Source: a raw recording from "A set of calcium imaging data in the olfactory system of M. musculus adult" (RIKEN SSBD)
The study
In vivo two-photon GCaMP imaging of the adult mouse olfactory system, from sensory neurons to mitral/tufted cells. The collection was made to compare activity during nasal airflow (natural breathing, artificial sniffing or continuous flow) and during odors at several dilutions.

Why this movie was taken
It is one trial of many, not chosen for what it shows. It films olfactory bulb glomeruli, with GCaMP (variant not recorded) probably in mitral/tufted cell dendrites (inferred). The odor, benzaldehyde 1:2000, is read from the file label; artificial sniffing at one cycle per 0.6 s is inferred. Stimulus times are not recorded; onset near 43 s is inferred from other trials in the series, and the end is unknown. Both panels show the same 477 x 24 µm strip (0.66 µm per pixel, enlarged 3x). Top: gray fluorescence. Bottom: dF/F against the 36-41 s mean; black no change, red +30%, yellow +80%, white +150% or more, blue -25%, cyan -50%. The 268 frames, 0.104 s apart, each average 3 scans and cover 36.0-63.8 s of a 70 s recording. The dF/F is blurred, detector offset is not subtracted, and motion and bleaching are uncorrected.

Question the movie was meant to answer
Does glomerular fluorescence change during the odor trial, and if so where, when, in which direction, and with any relation to the sniff cycle?

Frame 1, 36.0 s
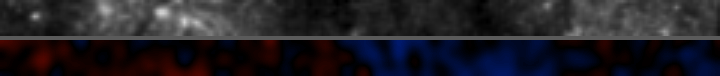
The strip crosses the glomerular layer of the olfactory bulb, where the axons of sensory neurons sharing one odorant receptor converge on a glomerulus and release glutamate onto the apical dendritic tufts of its mitral and tufted cells. Local interneurons, including periglomerular cells, adjust that input through inhibition. Here GCaMP, probably in the mitral/tufted dendrites, reports calcium entering as these cells depolarize and fire. In other work, airflow alone can drive some glomeruli through mechanically sensitive sensory neurons, so each sniff can pace the bulb even without odor. The trial will probably add benzaldehyde near 43 s to artificial sniffing, testing which glomeruli are excited, which are suppressed, and whether they follow the 0.6 s cycle.

For now the bulb is presumably in its pre-odor state. Two stretches of brighter, finely textured neuropil with small bright spots, probably glomerular dendrites, flank a dimmer stretch whose boundaries do not define individual glomeruli. Calcium signal lies close to the resting mean: slightly above it in much of the brighter neuropil on one side, and slightly below it across the dim stretch. These weak departures could reflect a sniff phase or ongoing activity, but noise and tissue movement could produce them too, especially where fluorescence is low, and one frame cannot separate these.

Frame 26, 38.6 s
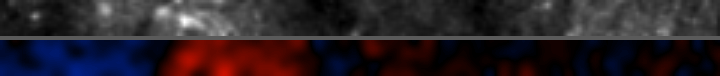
Airflow probably already paces part of the bulb, before the presumed odor onset. Calcium in part of the dim stretch, about 70 µm wide and probably one glomerulus, swings from 5-10% below rest to 5-10% above it every 0.6 s, with peaks near 36.3, 36.9, 37.6 and 38.1 s. The bright neuropil across a narrow dark gap from the fibrous tissue swings by about 5% at the same tempo, roughly 0.1 s later. This matches the inferred sniff cycle. In other work sensory axons and mitral/tufted cells lock to the sniff without odor, at least partly through mechanically sensitive sensory neurons (PMC7378796).

The fibrous neuropil behaves differently. It showed no clear rhythm, then between 38.4 and 38.6 s its calcium rose from rest to about 15% above it, 20% at its brightest, across about 100 µm, a plausible width for one mouse glomerulus. Its mitral/tufted tufts probably shared a burst of input, from airflow or ongoing activity. The neighbour across the gap is 5-10% below rest because it is in the trough of its own cycle, so its dip need not be inhibition. The landmarks hold their positions, so sideways drift is unlikely.

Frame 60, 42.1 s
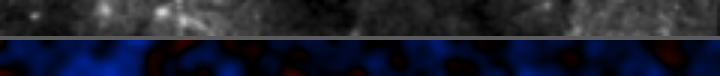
The active glomerulus has fallen quiet again, still before the presumed odor onset. Most of its calcium rise was gone within about 0.6 s, and by 39.7 s its fibrous neuropil was near or slightly below rest, where it has roughly stayed. The mitral/tufted tufts probably shared one brief burst, after which drive ended and calcium was cleared. No comparable rise follows on the next five sniffs, so the burst was not a response to every sniff.

The middle glomerulus, in the dim stretch, keeps its rhythm throughout, peaking at about 4-9% above rest near 38.7, 39.3, 40.0, 40.5, 41.1 and 41.7 s and dipping 5-10% below between. The neighbour across the dark gap follows each time about 0.1 s later, between roughly 9% above and 8% below rest. It is in another trough now, which is why it again reads as low. This steady pacing probably reflects airflow-driven input on every sniff, reaching some glomeruli and not others. The strip-wide dip at 41.5 s falls where several regions are near their troughs together, though a small depth shift could add to it. No odor response is evident yet.

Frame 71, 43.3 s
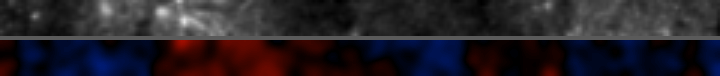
The fibrous glomerulus is beginning to become active again. Its calcium stayed near rest until about 43.1 s, then climbed over 0.2 s to roughly 5-12% above it across about 85 µm, with a weaker fringe toward the dim stretch. Sensory axons are probably releasing glutamate together onto its mitral/tufted tufts. The timing fits the presumed odor onset, but a rise this small, in a glomerulus that burst more strongly before odor, could equally be airflow-driven or spontaneous.

At the far end of the dim stretch calcium also moved, from about 8% below rest at 43.2 s to just above it now, so a second region may be starting in the same frames.

The middle glomerulus simply keeps its sniff rhythm, with peaks of about 7% near 42.4 and 42.9 s and a dip of 10% between. It is near a trough now. The neighbour across the dark gap peaked weakly at 42.5 and 43.0 s and is about 5% below rest, also near its trough, so its low value here is not evidence of inhibition.

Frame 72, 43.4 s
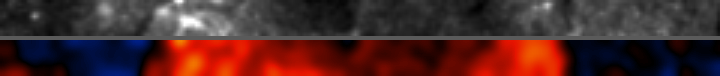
The bulb now shows a strong, multi-glomerular response, probably the first sniff carrying benzaldehyde. In about 0.1 s, calcium in the fibrous glomerulus climbed from roughly 5-12% to 20-40% above rest, already beyond its 38.6 s burst. The far end of the dim stretch, near rest a frame earlier, jumped to about 25-45% across some 60 µm, probably a second responsive glomerulus. It had already left its low by 43.3 s, so at this frame rate neither of the two clearly leads. The middle glomerulus rises to about 10%, which is no more than its ordinary sniff pulse would bring, so odor drive there is not yet shown.

Sensory axons are probably releasing glutamate onto several sets of mitral/tufted tufts almost together. The glomerulus across the dark gap stays about 5% below rest, and the bright neuropil beyond the second hotspot stays near it. Such sharp borders between tissues with stable landmarks argue for receptor-specific input rather than movement. The 43.3 s rise now looks like this response's leading edge rather than a separate burst, though a strong airflow-driven event remains possible.

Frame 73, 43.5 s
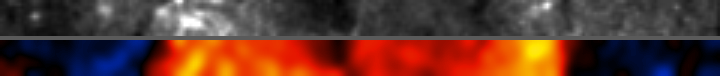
The middle glomerulus has joined the response. Its calcium climbed in 0.1 s from about 10% to roughly 25% above rest across about 80 µm, well past the 5-10% peaks it reaches on sniffs before odor. Benzaldehyde, or a stronger puff of air carrying it, has probably added to its usual sniff-paced input. A narrow seam of weakly changed tissue separates it from the fibrous glomerulus, so out-of-focus light from that side is a poor explanation. On the other side it grades into the second hotspot without a clear border, so some spillover remains possible there.

The early responders are still climbing, the fibrous glomerulus to about 30-60% and the second to about 80% at its core. All three began within about 0.1-0.2 s of one another, on what is probably a single sniff, so their order of recruitment cannot be resolved. Glutamate release may simply be weaker in the middle, so that it passes its ordinary range last. The flanking neuropil stays at or slightly below rest; any deepening is too small to call lateral inhibition.

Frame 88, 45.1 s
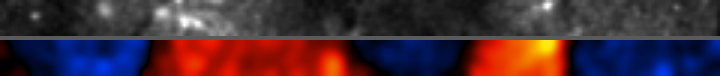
The glomeruli now part ways in time. The fibrous glomerulus surged past 150% above rest at its core by 43.7 s, then fell to roughly 20-30% by 45.1 s, with only a small lift near 44.8 s: one strong transient with a decaying tail. The second glomerulus pulses instead, peaking near 43.6, 44.1 and 44.8 s with its core at about 80%, 110% and 100%, and falling to 55-60% between. This spacing of about 0.6 s fits glutamate release on each sniff. The middle gives two enlarged pulses of about 30%, at 43.6 and 44.0 s, then only about 10% at 44.6 s. It now sits about 5% below rest, no deeper than its pre-odor troughs, so no undershoot is shown.

The glomerulus across the dark gap has lost its sniff pulse and sunk to 10-15% below rest, its whole width up to the gap; the far flank sinks to about 8% below. Landmarks stay within about half a micrometre, so sideways movement does not explain this. Odor has probably reduced the input there. In other work suppressed mitral/tufted calcium nearly always came with less glutamate (PMC8059884), though inhibition of the tufts is possible. From 44.3 s a roughly 15 µm spot at the fibrous stretch's edge stays active, possibly a tufted or periglomerular cell body.

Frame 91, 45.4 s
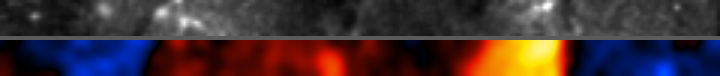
The second glomerulus is being driven again while the fibrous one fades. From 45.1 to 45.3 s, calcium in the second spread from a hot core to roughly 60-100% above rest across most of its width, then levelled off. After the peaks near 43.6, 44.1 and 44.8 s, this fourth rise, again about 0.6 s later, strengthens the case for sniff-paced glutamate release onto its mitral/tufted tufts, though the sniff times are unrecorded.

The fibrous glomerulus dropped from about 23% to 16% in one frame, then eased to about 10%. It shows no matching renewed rise, so its input has probably adapted or been inhibited. The middle glomerulus rose to about 10% above rest at 45.3 s and has begun to fall while the second is still high. That is its usual size of sniff pulse, slightly ahead of the second's, so airflow alone may account for it. The small spot keeps roughly 40-50% at its centre as the surrounding neuropil fades, consistent with slower calcium handling in a cell body. Both flanks remain below rest, and the one across the dark gap still shows no sniff pulse.

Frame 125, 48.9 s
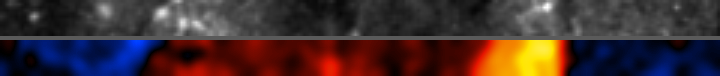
The second glomerulus settles into a regular train of pulses, probably one volley of glutamate from its sensory axons per sniff. Averaged across it, calcium peaks at about 65-70% above rest near 46.5, 47.1, 47.7, 48.3 and 48.9 s and falls to 35-40% between. The peaks shrank over the first few sniffs, from nearly 100% at 44.1 s, and have since held level, so adaptation was early and partial. Incomplete clearance between sniffs probably keeps the troughs high.

The fibrous glomerulus is weak but not silent: it lifts to about 10-20% near 46.6, 47.4, 47.9 and 48.4 s, a little after the second's peaks, and drops to about 5-8% between. Its tufts probably still receive small sniff-paced input. The middle keeps swinging between about 8% above and 8% below rest, as it did before odor, so benzaldehyde now adds little there. The small spot declines from about 45% to 30-35%, suggesting continued firing as well as slow clearance.

The glomerulus across the dark gap stays 10-14% below rest, with almost no sniff pulse although its middle neighbour still has one. The sniff itself therefore continues, and the loss is local to this glomerulus.

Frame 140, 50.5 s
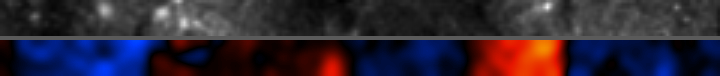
The second glomerulus keeps pulsing, probably because each sniff delivers a fresh volley of glutamate onto its mitral/tufted tufts. Its calcium peaks near 48.9, 49.5 and 50.2 s, with the core at roughly 80-100% above rest, and dips near 49.2, 49.9 and 50.5 s. This spacing fits the presumed 0.6 s cycle, so the current drop to about 35-50% is probably a trough, not the end of the odor. Incomplete clearance between pulses would keep calcium elevated throughout.

The middle glomerulus swings at the same tempo, from about 8% above rest to 9% below, no more than before the odor and slightly ahead of the second. It probably answers airflow rather than benzaldehyde here. The suppressed, almost pulse-free flanks and the fixed landmarks argue against movement as the main cause.

The fibrous glomerulus follows each pulse about 0.1 s after the second, but ever more weakly: about 15% at 49.1 s, 11% at 49.6 s and 8% at 50.3 s, with lows near rest. This is consistent with waning input. Its small spot stays near 30-35%, suggesting separate drive or slower clearance.

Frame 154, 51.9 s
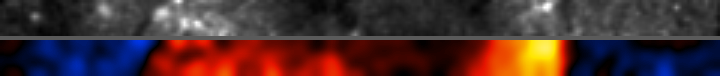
The fibrous glomerulus has fired more strongly again after seconds of fading. Its calcium gave only faint lifts of 5-7% around the second glomerulus's pulses at about 50.7 and 51.3 s, then rose between 51.7 and 51.9 s to roughly 15-30% across about 120 µm. Its fibres brightened in place, while the neighbour across the dark gap stayed about 10% below rest, so movement is an unlikely main cause. Its mitral/tufted tufts probably received a shared burst of glutamate, so the earlier fading had left the glomerulus excitable. Extra airflow drive, release from inhibition or ongoing activity could explain this burst, which resembles the pre-odor one at 38.6 s.

The second glomerulus kept pulsing, with troughs near 50.5, 51.0 and 51.6 s and a core near 90-100% at its peaks, strengthening the case for sniff pacing. The middle rises weakly at the same peaks, as it did before odor. The new burst coincides with the latest of these rises, so the same sniff probably triggered it, though the two before it had evoked very little.

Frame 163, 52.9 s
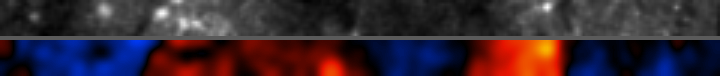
The fibrous glomerulus has given two larger pulses in a row on the second one's rhythm, so its burst was probably sniff-triggered rather than isolated. Its calcium peaked at 52.0 s, at roughly 15-40% above rest and about one frame after the second glomerulus, then fell to about 10-20% by 52.2 s. It was back near 15-30% at 52.5-52.6 s and has now sunk to about 5-15%. The second glomerulus's core swung in near step, from about 90-100% to 45%, back to 90-100% and down to about 55%.

The middle swings about 8% above rest at the peaks and 6-9% below in the troughs, as on every earlier sniff. The roughly 0.6 s spacing suggests that shared sniffs pace glutamate release in all three. The fibrous glomerulus's second pulse is slightly weaker, perhaps through adaptation or presynaptic inhibition of its axons; why its pulses grew again remains unclear. Its small spot holds about 30-40% through both troughs, while the steadily low flanks argue against movement as the source.

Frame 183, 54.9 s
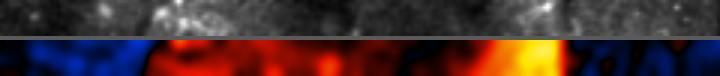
The second glomerulus is still being driven about 12 s after presumed odor onset, with no further adaptation. Its calcium peaks near 53.1, 53.7, 54.2 and 54.9 s, with the core at about 85-100% above rest, and dips near 53.4, 54.0 and 54.6 s to about 45-60%. The middle glomerulus keeps its own swing of about 8% either side of rest at the same 0.6 s tempo, so shared sniffs remain the best explanation of the timing.

The fibrous glomerulus follows the same sniffs with very uneven strength. It reaches only about 10% near 53.1 and 54.3 s, but nearly 20% near 53.8 s and again now, and sinks to about 3% at 53.5 s and rest at 54.8 s. Where its rise is clear it comes at or up to about a frame after the second's peak, so the timing is tight while the size is not. Its sensory input may vary from sniff to sniff, or a slow recovery may let it answer strongly only on alternate sniffs; four pulses cannot decide.

The small spot holds about 30-35% even at 54.6 s, supporting separate drive or slow clearance. Both flanks stay low with little pulsing, arguing against movement.

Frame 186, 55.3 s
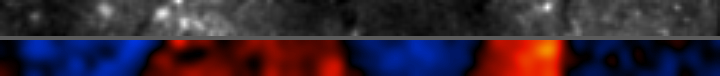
The three glomeruli have come down from another shared pulse, probably because glutamate release from their sensory axons paused between sniffs. The second glomerulus's core fell from about 95% above rest to roughly 50% in 0.3 s, close to its usual trough. The fibrous glomerulus crested one frame later, at roughly 15-30%, then eased to about 10-15%. It lagged the second in the same way at 52.0 s, so its tufts can follow the shared pulse slightly late.

The middle stayed near rest at 55.1 s, then dropped as a block to about 12% below by 55.3 s, a little deeper than the 8-10% of its earlier troughs. The last two troughs, near 54.0 and 54.6 s, were 0.6 s apart, so a trough about now is expected, although calcium may still be falling. Because the flanks stay low without a matching swing, bleaching or a depth shift is unlikely to be the main cause. Periglomerular inhibition between weak volleys could deepen the dip, but so could a loss of airflow-driven calcium included in the baseline. The small spot slipped from about 40% to 30%, so it is not fully insulated from the pulse.

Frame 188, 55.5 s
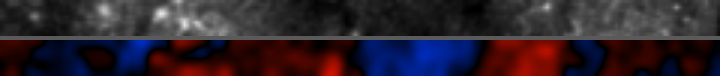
The second glomerulus is losing its drive more completely than in any earlier trough, possibly because the odor is ending. Averaged across it, calcium fell from about 35% above rest to 15% in 0.2 s, below every earlier low of 32-40% since its pulses became regular. Its next peak was due about now, 0.6 s after the one at 54.9 s, yet it is still falling. Glutamate release onto its mitral/tufted tufts has probably stopped or failed on this sniff, though one missing pulse does not yet prove odor offset.

The middle glomerulus has also missed most of its pulse: instead of its usual peak it lies about 12% below rest. The fibrous glomerulus changes little, staying mostly near 0-10% with its small spot around 20-25%.

Both flanks, low for the whole response, lift to near rest or slightly above within 0.1-0.2 s. Release from inhibition, recovering sensory input or altered airflow could explain this. A slight depth shift could contribute, since the lift spans distant tissue, but it stops at the borders of the same glomeruli that were suppressed.

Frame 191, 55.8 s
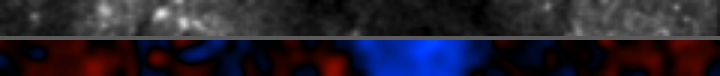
The second glomerulus has lost its odor-evoked calcium, probably because its sensory axons have stopped releasing glutamate. Its signal slid from about 15% above rest to rest in 0.3 s. About 0.9 s has passed since its 54.9 s peak, and the pulse due at 55.5 s never came. That favours odor offset over an ordinary trough.

The middle glomerulus sinks further, from about 12% to nearly 20% below rest across roughly 80 µm, about twice the depth of its usual troughs. It may be losing airflow-driven calcium included in its baseline, or its tufts may be inhibited as excitation ends. The fibrous glomerulus fades to patches near rest, while its small spot keeps about 15%.

Both flanks rise to about 7-8% at 55.7 s, then ease slightly. For the glomerulus across the dark gap this looks like the return of a sniff pulse, so a pause in sniffing is a poor explanation for the second's silence. Its rise beside the middle's fall also speaks against one strip-wide change in depth or airflow, and fits release from inhibition or recovery of its sensory input.

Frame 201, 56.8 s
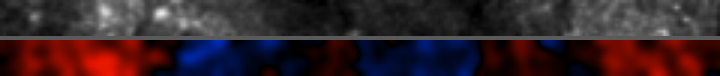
The bulb has shifted activity from its odor-driven glomeruli to its flanks, probably because benzaldehyde has gone while sniffing continues. The glomerulus across the dark gap, silenced throughout the odor, now pulses again: after 55.7 s it peaks near 56.3 and 56.8 s at about 17-18% above rest, brighter in places, falling to about 6% between. Three peaks about 0.55 s apart, near its pre-odor tempo, suggest that airflow-driven input has returned on a raised level of calcium, a rebound. The bright neuropil beyond the second glomerulus climbs more steadily, to about 12%.

The second glomerulus gives only weak lifts of 4-10%, near 56.0 and 56.5 s. With no full pulse for almost 2 s, odor offset is likely. The middle resumes its sniff pulses from a lowered level, reaching about 7% below rest at 56.1 s and 1% below at 56.7 s, with a dip to 15% below between. Its depression is thus lifting gradually, pulse by pulse.

The fibrous glomerulus sinks about 10% below rest beside the gap while its neighbour rises, and the small spot fades to about 5%. These opposite changes in adjoining bright tissue weaken a simple depth shift, without excluding it.

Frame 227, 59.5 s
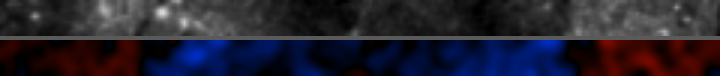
Sniff-paced activity continues in the undriven glomeruli while the odor-driven ones stay off, which strengthens the case that benzaldehyde has ended. The glomerulus across the dark gap pulses every 0.6 s, peaking at about 17-19% above rest near 57.5, 58.0, 58.7 and 59.2 s and falling to about 5% between. It is in a trough now. Its mean stays some 12% above the pre-odor level, so airflow-driven input probably rides on a rebound. The far flank varies less, staying mostly around 5-15%.

The middle glomerulus pulses at the same tempo, about 0.1 s earlier, and its depression fades steadily: its peaks rise from about 1% above rest at 57.2 s to 6% at 58.5 s, and its mean is back at rest by about 58.6 s. The dip after odor therefore lasted some 3 s. Periglomerular inhibition or reduced sensory input that wears off slowly could produce it.

The second glomerulus gives one modest lift, about 14% at 57.2 s, smaller ones until 58.4 s, then sinks to about 10% below rest. Its sensory axons probably release little glutamate now. The fibrous glomerulus remains about 5-10% below rest beside the gap, perhaps through lingering inhibition or loss of baseline activity.

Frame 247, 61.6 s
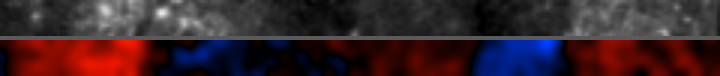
The middle glomerulus and the one across the dark gap keep pulsing on every presumed sniff, probably because airflow-driven input continues after the odor has gone. Calcium in the middle rises to about 5-10% above rest near 59.6, 60.3, 60.9 and 61.5 s and falls 5-10% below between. The gap neighbour follows each time about 0.1 s later, with peaks of about 17-22% above rest near 59.8, 60.4, 61.0 and 61.6 s and lows of 5-7%. Its pulses are now slightly larger than before the odor.

The second glomerulus does not follow: it lies about 10-13% below rest with almost no rhythm, and meets the pulsing middle at a sharp border. Its tufts may be inhibited or have lost baseline drive, though slow bleaching could contribute. The fibrous glomerulus stays mostly below rest. The far flank dips near rest at 61.3 s, then recovers, so some movement remains possible there, although landmarks show no appreciable displacement in step with the sniff.

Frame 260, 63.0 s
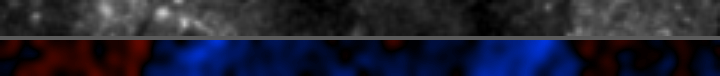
Airflow-driven input probably still paces the glomerulus across the dark gap, sniff by sniff, about 20 s after presumed odor onset. Averaged across it, calcium peaks at roughly 22% above rest at 61.6 s, 23% at 62.2 s and 17% at 62.8 s, falling to about 5% between. Three peaks 0.6 s apart match the presumed sniff cycle.

The middle glomerulus keeps the same tempo and again starts slightly earlier: it jumps from about 6% below rest at 61.8 s to 10% above at 62.0 s, while the gap neighbour is still low, and peaks near 62.1 s. The constant lead of about 0.1 s could mean that its sensory axons are driven earlier in each sniff, or that calcium simply rises faster in its tufts.

The second glomerulus stays about 10-15% below rest and the fibrous one about 5-10% below, neither recovering odor-like activity. At 63.0 s nearly the whole strip dips, with the far flank near rest and the gap neighbour lower than in its recent troughs. A shared lull between sniffs could explain this, but movement in depth may contribute.

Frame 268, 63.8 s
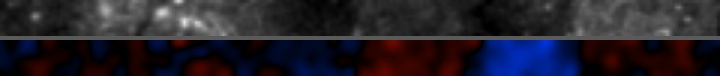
Airflow-driven input probably reaches the middle glomerulus first in each sniff and the one across the dark gap about 0.1 s later. After a strip-wide low near 63.0 s, calcium in the middle jumps within a frame or two to roughly 12% above rest at 63.3 s, then fades. The gap neighbour climbs more gradually to about 12% at 63.4-63.5 s and is back near rest by 63.7 s. The middle rises again to about 6% at 63.8 s while its neighbour stays quiet, repeating the same lead at the 0.6 s tempo. The gap neighbour's smaller peak and lower trough suggest that its post-odor rebound is fading, although the strip-wide low could contribute.

The second glomerulus holds 10-15% below rest beside these pulses, so movement alone explains them poorly. The far flank's brief lift at 63.3-63.4 s could be weak sniff drive or residual motion.

The fibrous glomerulus recovers from about 5-10% below rest to patchily near it, perhaps as inhibition eases or baseline input returns. Without later frames, a lasting recovery cannot be claimed.

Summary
In a glomerulus, sensory axons sharing one odorant receptor excite mitral/tufted dendrites, while local interneurons adjust the exchange. GCaMP, probably in those dendrites, reports the resulting calcium. Before the presumed odor onset, the middle glomerulus and the one across the dark gap already pulsed every 0.6 s, probably driven by airflow, and the fibrous one fired one brief burst (38.6 s). From 43.3-43.5 s the fibrous, second and middle glomeruli rose on one sniff. The fibrous one passed 150% above rest by 43.7 s, fell to 20-30% by 45.1 s, then followed the sniffs with small, uneven pulses. The second pulsed on every sniff until 54.9 s, its peaks declining over the first few sniffs and then steady. The middle gave two enlarged pulses, then returned to its ordinary swing. The glomerulus across the gap sank 10-14% and lost its sniff pulse; the far flank sank more weakly. At 55.3-55.8 s, probably odor offset, the second lost its signal and the middle fell nearly 20% below rest, recovering over about 3 s. Both flanks rose above rest, and the gap glomerulus resumed its pulses.

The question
Largely answered. Fluorescence rises in three adjoining regions from 43.3-43.5 s, and the second stays elevated until about 55.5 s. It falls in both flanks during the response, in the middle after it, and in the second late on (10-15% below rest). The drops and rebounds follow glomerular borders while landmarks stay within about half a micrometre in plane, so sideways movement is not the cause; a depth shift or bleaching could still contribute. Pulses at a 0.60 s period match the inferred sniff cycle in the middle throughout, in the gap glomerulus before and after odor, and in the second during odor. Without recorded sniff times, their absolute phase is unknown. In the companion airflow trial of the same strip, the middle and gap glomeruli rose and the second sank slightly, so the second's strong response here is probably to benzaldehyde rather than to flow. With inferred onset, unknown offset and one trial, this is likely, not shown.

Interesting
1. The odor silences one glomerulus's sniff pulse while another keeps its own. The gap glomerulus drops from a swing of about 5% to 1% during the response, although the middle still swings by 8%, so the sniff itself continues. Presynaptic inhibition of its axons, lateral inhibition of its tufts or less receptor activation could do this; elsewhere suppressed mitral/tufted calcium nearly always came with less glutamate (PMC8059884). I am confident of the loss, less of its cause. Imaging glutamate and calcium together, with GABA-B receptors blocked, would test it.

2. Activity reverses at the presumed offset: the flanks overshoot as the second falls silent and the middle dips (55.5-58 s). Release from inhibition is possible. In the airflow trial the middle and gap glomeruli fell together when flow probably ended, so a simple change of flow fits poorly here. Varying odor duration with interneurons silenced would separate these.

3. The fibrous glomerulus responds with one huge surge, fades, then grows again at 51.9 s. Adaptation or presynaptic inhibition may set this, but weaker bursts also occur before odor and in the airflow trial, so ongoing activity contributes. Repeat trials imaging axons and dendrites together would tell.

